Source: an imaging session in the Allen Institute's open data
# Inhibitory neurons that hold a motionless picture, down to the position of its stripes

A picture that does not move might be expected to fade from visual cortex within seconds. In this mouse it did not fade from the inhibitory neurons. Some switched on when one particular grating appeared and stayed on for a minute, until it was replaced. Many ignored a second grating with the same orientation. Across the population, the preference for one grating over another was at least as strong after 20 seconds as after five.

Running revealed differences in timing. Most of the interneurons it excited rose with the first steps. About a quarter, more common near the cortical surface, followed two to three seconds later, and were on average pushed down by the same visual events that excited the prompt cells.

These observations come from one hour in one animal. Findings from other studies carry a citation or are called known, and the proposed mechanisms are interpretations.

## The circuit and the experiment

Inhibitory interneurons regulate when and how strongly the excitatory cells of primary visual cortex fire. The main families have different known targets. Parvalbumin (PV) cells inhibit cell bodies, somatostatin (SST) cells inhibit dendrites, and VIP cells mainly inhibit other interneurons, especially SST cells. Neurogliaform cells, common in layer 1, supply slow and diffuse inhibition. Here all families were targeted together with the calcium indicator jGCaMP8s, so no cell's family is known.

Two-photon imaging followed 682 interneurons about 11 times a second, in eight planes from 50 to 306 µm deep and 400 µm across. This spans roughly layer 1 to the bottom of layer 2/3. Activity is given as percent change in fluorescence (ΔF/F). A cell counts as responsive if shuffled data matched its effect less than 1% of the time.

The mouse, a six-month-old male, was at an early stage of learning to report visual changes. A grating, static in the standard protocol (Groblewski et al., 2020), stayed on the screen for 7 to 87 s and then turned by 90°. A prompt lick earned water, and changes came only after a pause in licking. There were 189 changes among four gratings: two vertical and two horizontal. The two members of each pair, called twins here, are 180° rotations of each other. They share an orientation and, since the protocol centres a black–white edge on the screen, presumably have their light and dark stripes swapped.

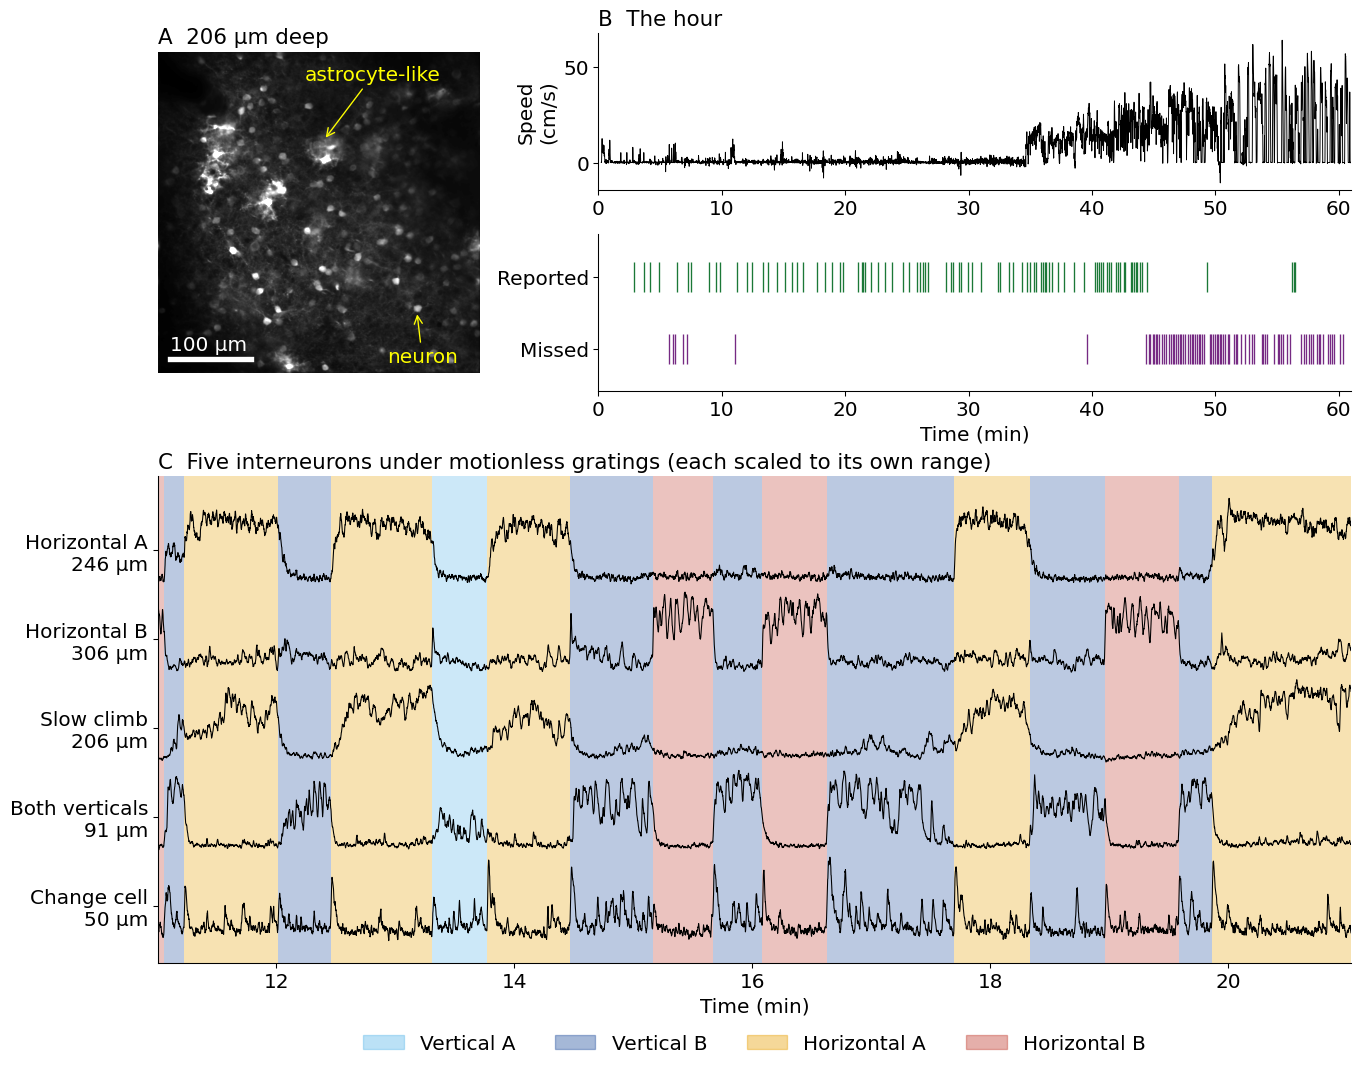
The mouse passed through three states (panel B). For 35 minutes it sat and worked. Then it ran and kept working. At 44 minutes it abruptly stopped responding and went on running. It may have been sated, although it still licked at most free drops of water. Leaving aside 12 such free rewards, it reported 87 of 94 changes before that point, with a median delay of 0.42 s, and 5 of 83 afterwards. While sitting it also licked impulsively, often enough to have caught about half the changes by luck.

The indicator also filled bright, bushy cells that look like astrocytes (panel A). They are not among the 682, and neither are neurons lying within their branches. Their fluorescence wandered by about 20% over the hour but changed little from second to second. That makes them a rough gauge of fast optical artefacts, such as those that blood flow is known to cause (Yogesh et al., 2025).

## 1. Selectivity persists while the picture stays still

The cells in panel C above are among the clearest examples. The top two act almost as switches, each for one grating. The third climbs for tens of seconds.

Milder versions were the rule. Between 3 and 7 s after a change, 525 cells (77%) distinguished among the gratings, after allowing for running, licking and slow drift. The share was 63% above 150 µm and 83% below. In a typical selective cell, the best and worst gratings differed by 23% ΔF/F, and the grating explained about a fifth of the remaining trial-to-trial variation. The astrocyte-like cells differed by under 2%.

The population mean hardly depended on the grating, staying between 20 and 23% ΔF/F. The picture mainly determined which interneurons were active. That pattern identified the grating on 184 of 189 held-out presentations, where chance is one in four. It was still right on 54 of 56 presentations at 20 s, and on 15 of 16 at 40 s.

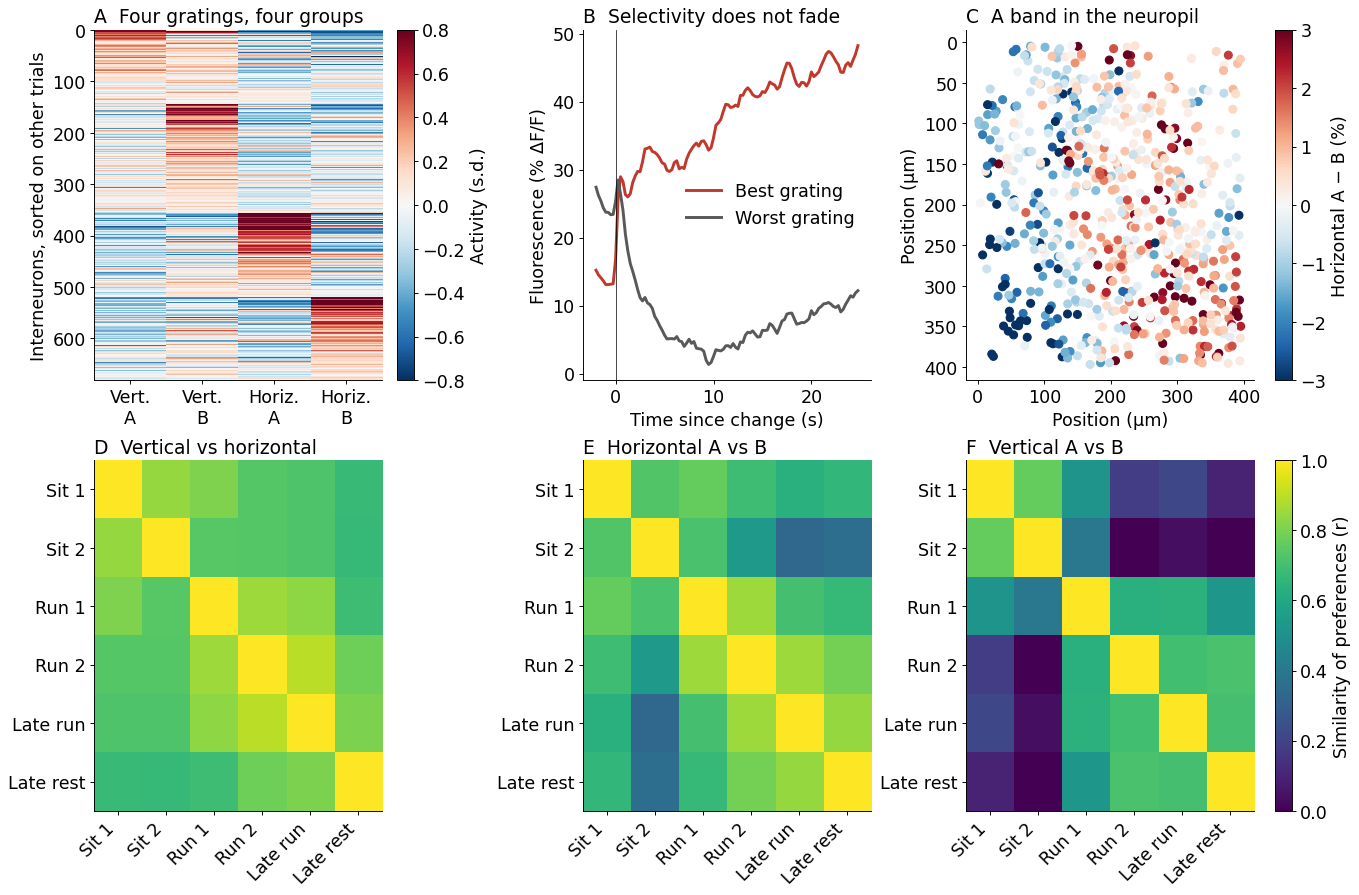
Panel B follows 451 cells, chosen for their selectivity on short presentations, through 49 long ones, mostly from the sitting period. The gap between best and worst gratings widened from 24% ΔF/F at 3–7 s to 36% at 20–25 s, a factor of about 1.5 (95% interval 1.3 to 1.6). The widening was complete by 10–15 s. By 20–25 s, activity under the best and worst gratings had both risen by about half, so the preference was larger but proportionally no sharper. Only 14% of these cells lost more than half their selectivity.

Slow calcium accumulation and recovery from a lull after drinking may explain the widening. Firing inferred from the fluorescence showed an onset burst and then a plateau, on which the gap grew by a smaller factor of 1.3. After missed changes, with no water to drink, the gap widened in fluorescence but hardly at all in inferred firing. Persistence is therefore the firmer result. Its probable source is continuing visual input, refreshed by small eye movements.

## 2. Cells distinguish gratings of the same orientation

A cell that cared only about orientation would treat twins alike. Yet 425 cells (62%) distinguished at least one pair of twins. Half of all cells told the horizontal twins apart and 29% the vertical twins, while 314 (46%) distinguished vertical from horizontal. On held-out trials, a selective cell's best grating exceeded its own twin by 22% ΔF/F and the perpendicular gratings by 23%. On average, the twin was as poor a stimulus as the wrong orientation (panel A, which groups cells by their best grating). Only 19% of selective cells owed more than three-quarters of their selectivity to orientation.

This is unexpected. In anaesthetised mice, PV and VIP cells have been described as broadly tuned, with overlapping regions of response to light and dark (Mesik et al., 2015), which should make them fairly indifferent to stripe position. One possible reconciliation is that a motionless stripe acts as a lasting patch of light, dark or edge. A small imbalance in a cell's inputs then has many seconds to show itself.

The neuropil, the mesh of labelled processes between cell bodies, partly supports a spatial reading. Its preference between the horizontal twins varied smoothly across the field (panel C), as expected if stripes are laid across the cortical map of visual space, although the vertical twins gave no clear map. For the horizontal twins, position explained 29% of the neuropil's variation in held-out planes, but almost none of the variation among cell bodies. Cells within 50 µm of each other preferred the same horizontal twin only 60% of the time, against 50% for distant pairs.

Each interneuron thus has a largely individual preference, which suggests that it draws on a particular set of inputs. The preferences are not borrowed from the neuropil: they were about six times larger in the cell bodies, and 77% of cells were selective with or without neuropil subtraction.

## 3. The code for vertical stripes shifted partway through the hour

Panels D to F compare the cells' preferences across six stretches of the session. Between the sitting period and the rest of the hour, orientation preferences held well, with a correlation of 0.79 across cells. Preferences between the horizontal twins held moderately, at 0.63. Preferences between the vertical twins largely rearranged, at 0.29, although they were reliable within each period.

A readout based on the sitting period later named all 62 horizontal presentations correctly, but only 43 of 63 vertical ones. Every error was a confusion between twins.

The likeliest cause lies in the eye. Head-fixed mice move their eyes mainly horizontally (Meyer et al., 2020). A sideways shift of gaze moves vertical stripes across a cell's receptive field but slides horizontal stripes along themselves. Tissue drift is a poor explanation, since focus ended within 1.5 µm of where it began and orientation preferences survived.

Two results complicate this reading. The new pattern persisted during late rests, which resembled late running (0.71) and not early sitting (about zero), so running as such does not set it. The horizontal code also drifted, falling to 0.34 between the least similar stretches. A lasting change in gaze or posture would fit, but eye position was not available and this remains a hypothesis.

## 4. The strongest change signals lie at the top and bottom of the sampled depth

A brief burst marked each change. Within 0.3 s, 354 cells (52%) rose, typically by 10% ΔF/F, and 47 (7%) fell. A quarter of all cells rose for each of the four gratings. Excited cells made up 75% of the two deepest planes, nearest the thalamic input to layer 4, and about half of the others, apart from a low of 29% at 206 µm.

Thirty-five cells had especially large bursts, which over the first second exceeded the standard deviation of their own activity. They formed 13% of cells in the two shallowest planes, 2% in the middle four and 8% in the deepest two. The bottom trace in the first figure is one of them. Cells like these could deliver a general pulse of inhibition to layer 1 dendrites whenever the scene changes.

Cells had a repeatable order. Among 231 clear responders, the middle 80% reached half their peak within a span of 140 ms, and their ranking held across separate trials (correlation 0.75). The order was unrelated to depth, so no wave climbed through the layers at this resolution. Each cell's own inputs and calcium handling probably set its timing.

## 5. Running recruits some cells promptly and others seconds later

In the last 13 minutes the mouse alternated between sprints and rests, which separates running from slow drift. Running raised activity in 395 cells (58%) and lowered it in 58 (9%). Cell by cell, these effects only loosely matched those at the first switch to running, at 35 minutes (correlation about 0.3). Widespread excitation of interneurons by locomotion is well known. What stands out here is its timing.

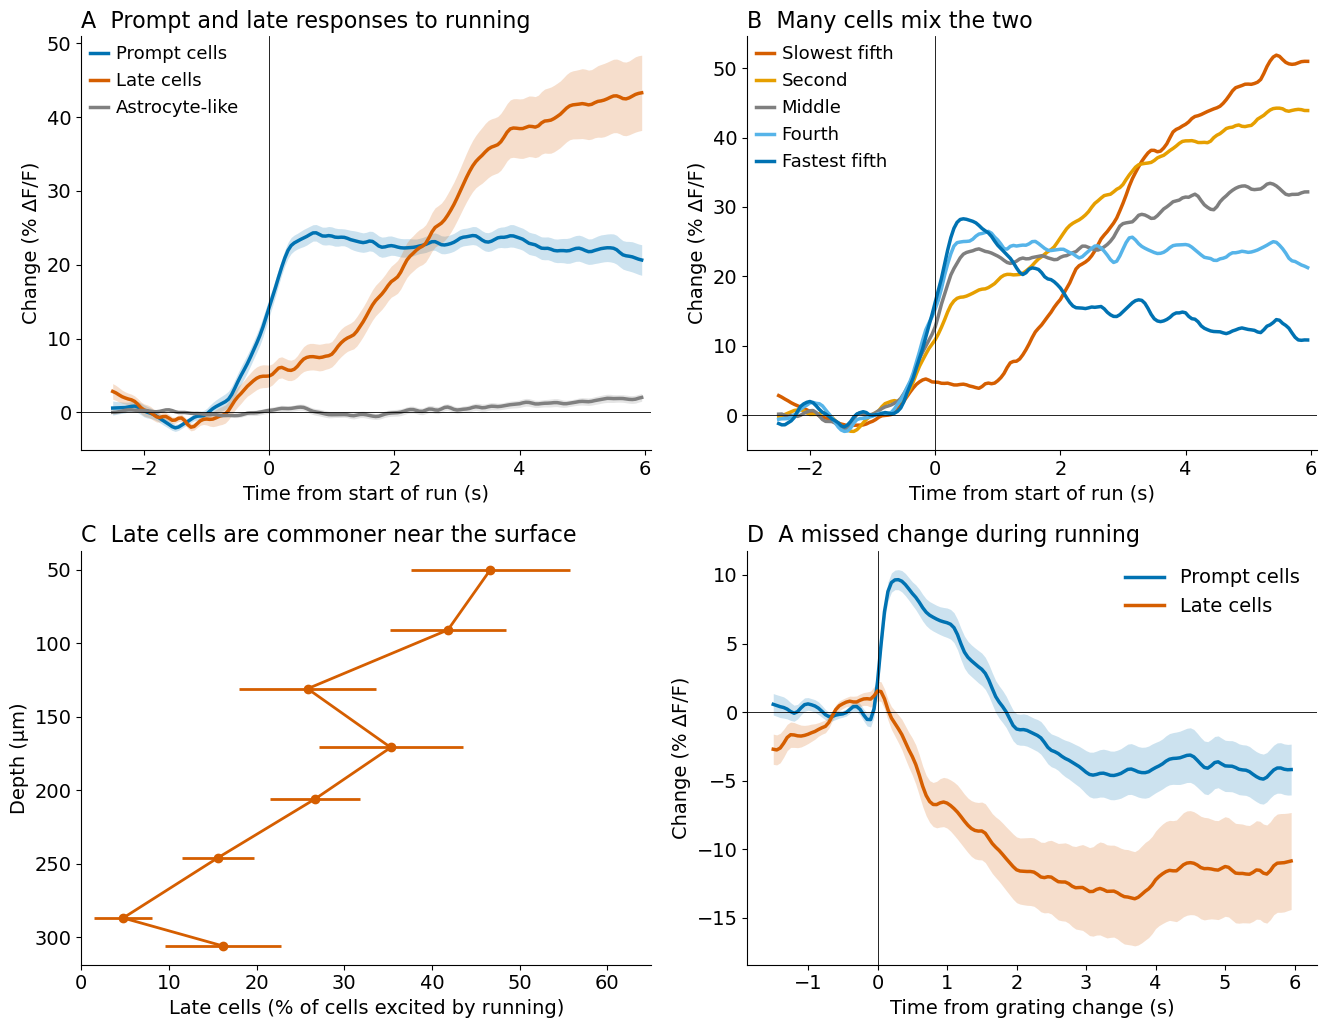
Across 30 starts, about three-quarters of the excited cells were prompt, reaching half their peak within 1.5 s (panel A; shading and bars show standard errors). They typically did so with the first steps, and settled about 22% ΔF/F above rest. The remaining quarter, the late cells, took about 2.4 s but climbed further, to about 40%.

The two are parts of a graded range, with no clear gap between them. Many cells combined a quick jump with a slow climb, each in its own proportion. Cells ranked by that proportion on starts near a grating change kept their order on the 11 starts far from any change (panel B; correlation 0.8).

Late cells made up 44% of the running-excited cells in the top 100 µm and 13% of those below 240 µm (panel C). The active inhibitory population therefore changes in composition over the first seconds of a run, with many superficial cells joining last. The delay is not simply a sluggish indicator, because prompt and late cells rose about equally fast when the sitting mouse licked.

The cells also differed in vision. A grating change excited about three-quarters of prompt cells but only a fifth of late cells. After changes that the running mouse ignored, late cells fell by 10% ΔF/F and stayed low for seconds (panel D). Slowing may contribute: on the dozen or so trials with no net loss of speed, the fall was a less certain 6 to 8%. In the sitting mouse, when the cells were less active to begin with, they barely fell.

VIP cells are known to be excited by running and suppressed by high-contrast gratings, which drive their SST antagonists (Millman et al., 2020). The late cells may include many VIP cells, perhaps along with neurogliaform cells, and the prompt cells many PV and SST cells.

A guess at the delay follows. The start of a run may jolt the retinal image, so that the circuit treats it as a visual change and briefly inhibits the late cells. Consistent with this, the 35 strongest change cells rose by 30% ΔF/F at starts with no grating change, then fell back to under 10% within a few seconds. A slowly building neuromodulatory input would explain the delay too.

## 6. A fruitless lick raises mean activity as much as a rewarded change

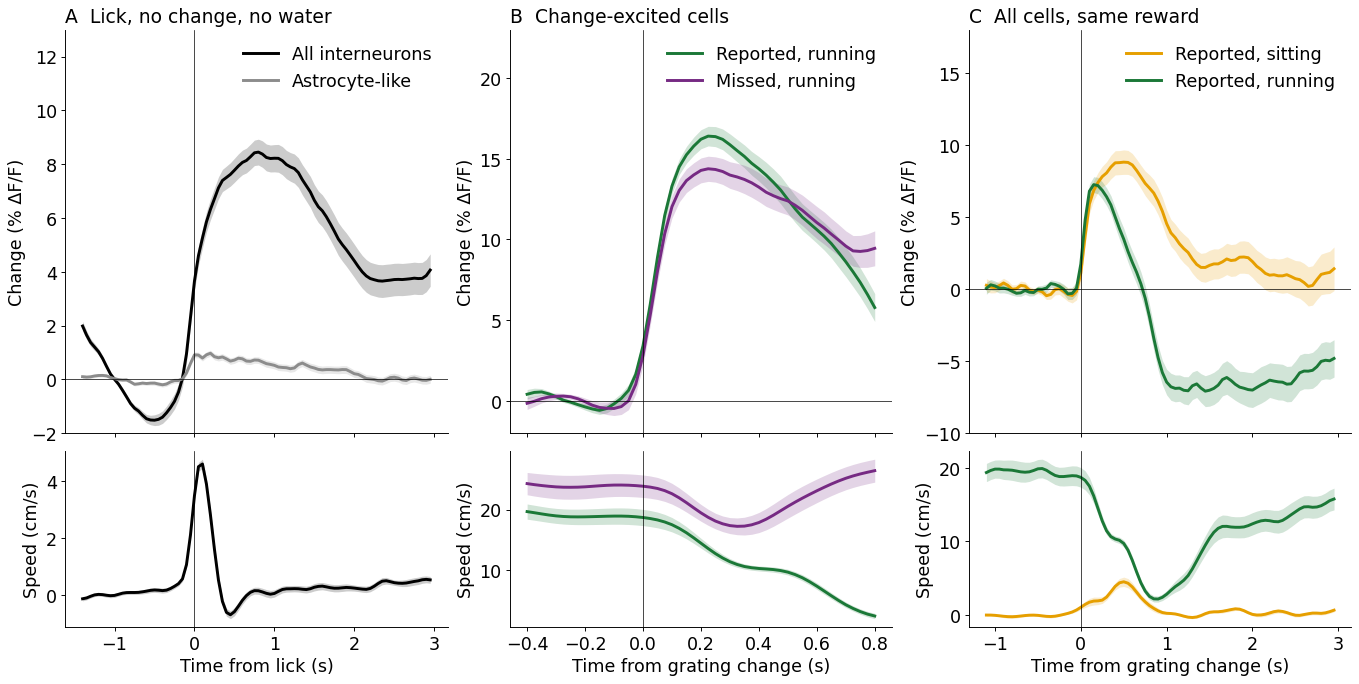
While sitting, the mouse began 396 bouts of licking with no change on the screen and no water. These came with a small push on the wheel (panel A). They excited 566 interneurons (83%) and suppressed 30. The population rose by 7.7% ΔF/F, matching the 7.4% that followed real changes in the same period; both rises started from the lull that accompanies a pause in licking. The astrocyte-like cells rose by 1%, so image movement is unlikely to account for it.

The equal means hid different patterns. Across cells, the response to a fruitless lick partly resembled the response to a reported change (correlation 0.6), but bore little resemblance to the response to a missed one (0.2). Seeing a change and acting on it thus appear to drive the cells in different proportions.

Reward had no fixed signature in the population mean (panel C). One to two seconds after a reported change, activity was 2% above its previous level if the mouse had been sitting. It was 7% below if the mouse had been running and braked to drink. The same water accompanied opposite changes, each following the change in movement.

The probable driver is a shared movement or arousal input, which these data cannot divide into tongue, body and pupil components. A reward signal in a minority of cells remains possible. But beyond the visual burst, much of what looks like a task response in these interneurons also occurs when the animal merely acts.

## 7. The circuit kept signalling changes after the mouse quit

Because the mouse started running nine minutes before it stopped working, reported and missed changes can be compared during locomotion (panel B). In the first quarter second, before the typical lick, change-excited cells rose by 12.8% ΔF/F on 37 reported changes and by 11.7% on 35 missed ones. The difference was not reliable (95% interval −1 to +3 points), and the pattern across cells was similar (correlation 0.87). The sustained pattern identified the grating on 83 of all 85 missed changes.

The body still reacted as well. On the changes missed while running, speed dipped from 24 to 17 cm/s about a third of a second after the grating turned, then recovered without a lick. The change was reaching both cortex and movement. The failure most likely lay in the motivation to lick, beyond this circuit. Misses came mostly later than hits and at higher speeds, however, so a modest effect of engagement could be hidden.

## 8. Almost no interneuron was indifferent to everything

Only 32 cells (5%) showed neither a grating preference nor any response in the first second after a change, and they tended to have weak signals. Of these, 27 followed running or licking, leaving five with no detected correlate. Wholly silent cells may have escaped detection, so this describes the visible population.

For nearly all of these cells, then, activity reflected the picture, the animal's movement or both, in proportions that differed from cell to cell. Molecular subtype is known to predict how strongly an interneuron follows behavioural state (Bugeon et al., 2022). Whether the switch-like cells, the superficial change cells and the late running cells are distinct molecular types is the main question this session leaves open.

